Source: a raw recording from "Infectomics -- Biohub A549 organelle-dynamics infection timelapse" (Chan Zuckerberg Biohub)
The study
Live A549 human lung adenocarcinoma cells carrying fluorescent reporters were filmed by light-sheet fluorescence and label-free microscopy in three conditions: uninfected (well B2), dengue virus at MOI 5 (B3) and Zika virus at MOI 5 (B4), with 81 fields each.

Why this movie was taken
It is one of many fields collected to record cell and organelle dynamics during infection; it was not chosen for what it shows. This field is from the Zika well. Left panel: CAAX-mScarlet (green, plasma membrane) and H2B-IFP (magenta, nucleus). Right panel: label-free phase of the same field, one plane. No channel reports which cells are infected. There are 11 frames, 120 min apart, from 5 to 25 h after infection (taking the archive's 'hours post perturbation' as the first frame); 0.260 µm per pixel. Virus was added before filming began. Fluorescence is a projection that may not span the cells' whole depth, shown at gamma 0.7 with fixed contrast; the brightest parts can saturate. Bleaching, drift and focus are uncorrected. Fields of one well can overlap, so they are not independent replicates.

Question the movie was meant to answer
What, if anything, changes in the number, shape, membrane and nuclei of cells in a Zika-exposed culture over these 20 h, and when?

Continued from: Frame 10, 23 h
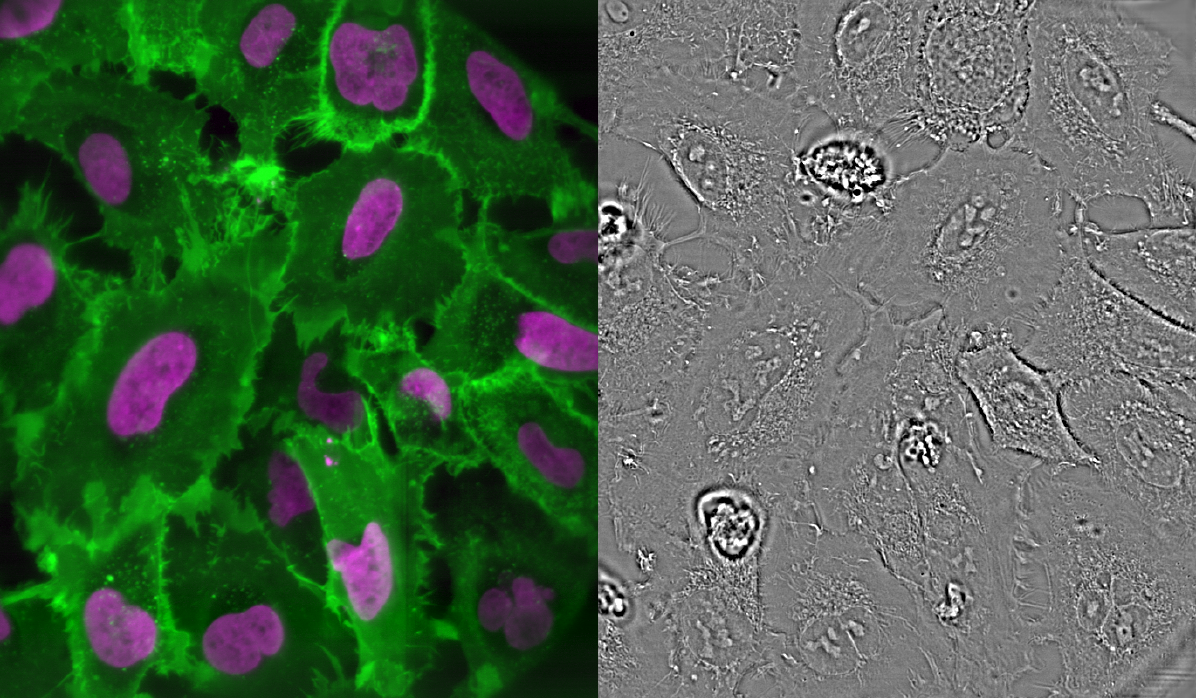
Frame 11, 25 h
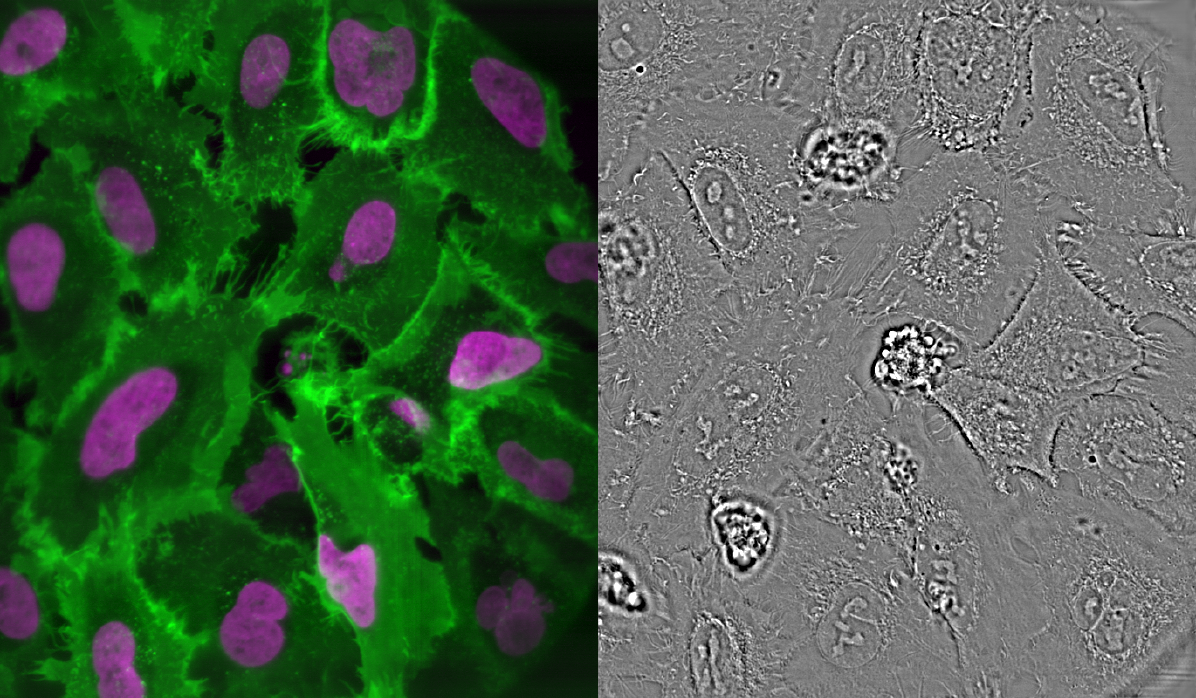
One of the two presumed daughters has most likely died by apoptosis, the fourth clear death in this field since 15 h. Its curved, weakly H2B-labelled nucleus has been replaced by a few small round bodies in a refractile bleb cluster, and its neighbours now border a fresh gap bridged by membrane threads. The other daughter remains spread, with a ragged nucleus. If they were sisters, having divided did not protect this one.

The polygonal cell stays attached, but its nucleus is now a narrow wedge beside a rounded, H2B-free area dotted with CAAX puncta. A similar hollow was present at 19 h, absent at 21 h and back at 23 h, so it is not a steadily growing compartment. Viral ER, Golgi, endosomes, a folded nucleus or a nucleus partly outside the imaged depth could each explain it.

The thick upper cell persists, its nucleus now about 475 µm², and neighbours still spread. Three uninfected fields filmed the same way lost no cell to clear apoptosis by 25 h, so light alone is an unlikely cause. That makes Zika a reasonable suspect, but infection in these cells is unmarked and the fields are few.

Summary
A549 cells hold a loose epithelial sheet by balancing lamellar spreading, contact with neighbours and actomyosin contraction, and their soft nuclei deform as they move. From 5 to 13 h, these cells crawled, swapped neighbours and closed gaps, while nuclear buds and notches came and went in interphase. By 15 h, one spread cell had broken into blebs containing dense H2B bodies, most likely by apoptosis. By 17 h, two faintly labelled cells replaced one, probably after an unseen mitosis. At 19 h, two more cells were blebbing, and by 21 h both had died. By 25 h, one presumed daughter had probably died too. Further refractile bodies at the left edge may be more deaths.

The corpses generally lost reporter signal within a few hours but often stayed refractile in phase, so they were dismantled faster than they were removed. Survivors spread over much of the lost area. Zika may be driving the deaths, but they come early for it: in other work on A549 cells, virus output climbs from 16 h with no visible death at 24 h at a lower dose (PMC8265652), and apoptosis was reported at 48 h after a high dose (PMC7349056).

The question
The movie answers partly. Visible nuclei numbered about 14 at 5 and 7 h, 11 at 9 and 11 h, and about 18 at 25 h, partial ones included. Because this rise came despite four deaths and only one likely division, it mostly reflects immigration. Cell shape and membrane changed throughout through spreading, ruffling and retraction; death-associated blebbing and fragmented nuclei were clear only from 15 h (15, 19, 21 and 25 h frames). Three uninfected fields show no clear apoptosis over the same hours and at least nine mitotic figures, against none caught here. A second Zika field has two cells breaking up at 23 to 25 h, and a dengue field also has a dying cell at 21 h. Late death therefore goes with virus-exposed wells in these few fields, and light alone is an unlikely cause. Bent, lobed and budded nuclei also occur in the uninfected fields, so they are no sign of Zika. Infection is unmarked, so no single death can be assigned to virus.

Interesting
1. Nuclei of two thick cells change late. The polygonal cell's nucleus shows an H2B-free hollow at 19, 23 and 25 h but not at 21 h. This could be viral ER, Golgi, endosomes, folding or a nucleus partly outside the imaged depth. The upper cell narrowed from about 47 to 28 µm between 19 and 25 h while its lobed nucleus grew from about 315 µm² at 15 h to 475 µm² at 25 h, with little change in total H2B. Flattening or swelling could do this. Confidence is good in the sizes, low in the cause; volumetric imaging with ER and Golgi markers, then staining for NS3 or dsRNA, would test it.

2. One nucleus at the lower right is a cluster of lobes from 17 h, when it enters, to 25 h, and another cell has a small H2B body beside its nucleus at 25 h. Failed mitosis or a micronucleus is possible. The uninfected fields contain stable lobed nuclei and small H2B bodies too, so a viral cause is not needed. Confidence in the shapes is good; counts across the three wells would show whether infection raises their frequency.

3. H2B level did not mark the cells that died. Two of the four had weak H2B (the lower cell and the presumed daughter), while the first and central cells were as bright as most neighbours. With four deaths, chance mixing is enough to explain this. Tracking H2B before death across many fields, with a caspase reporter and infection staining, would test for a link.

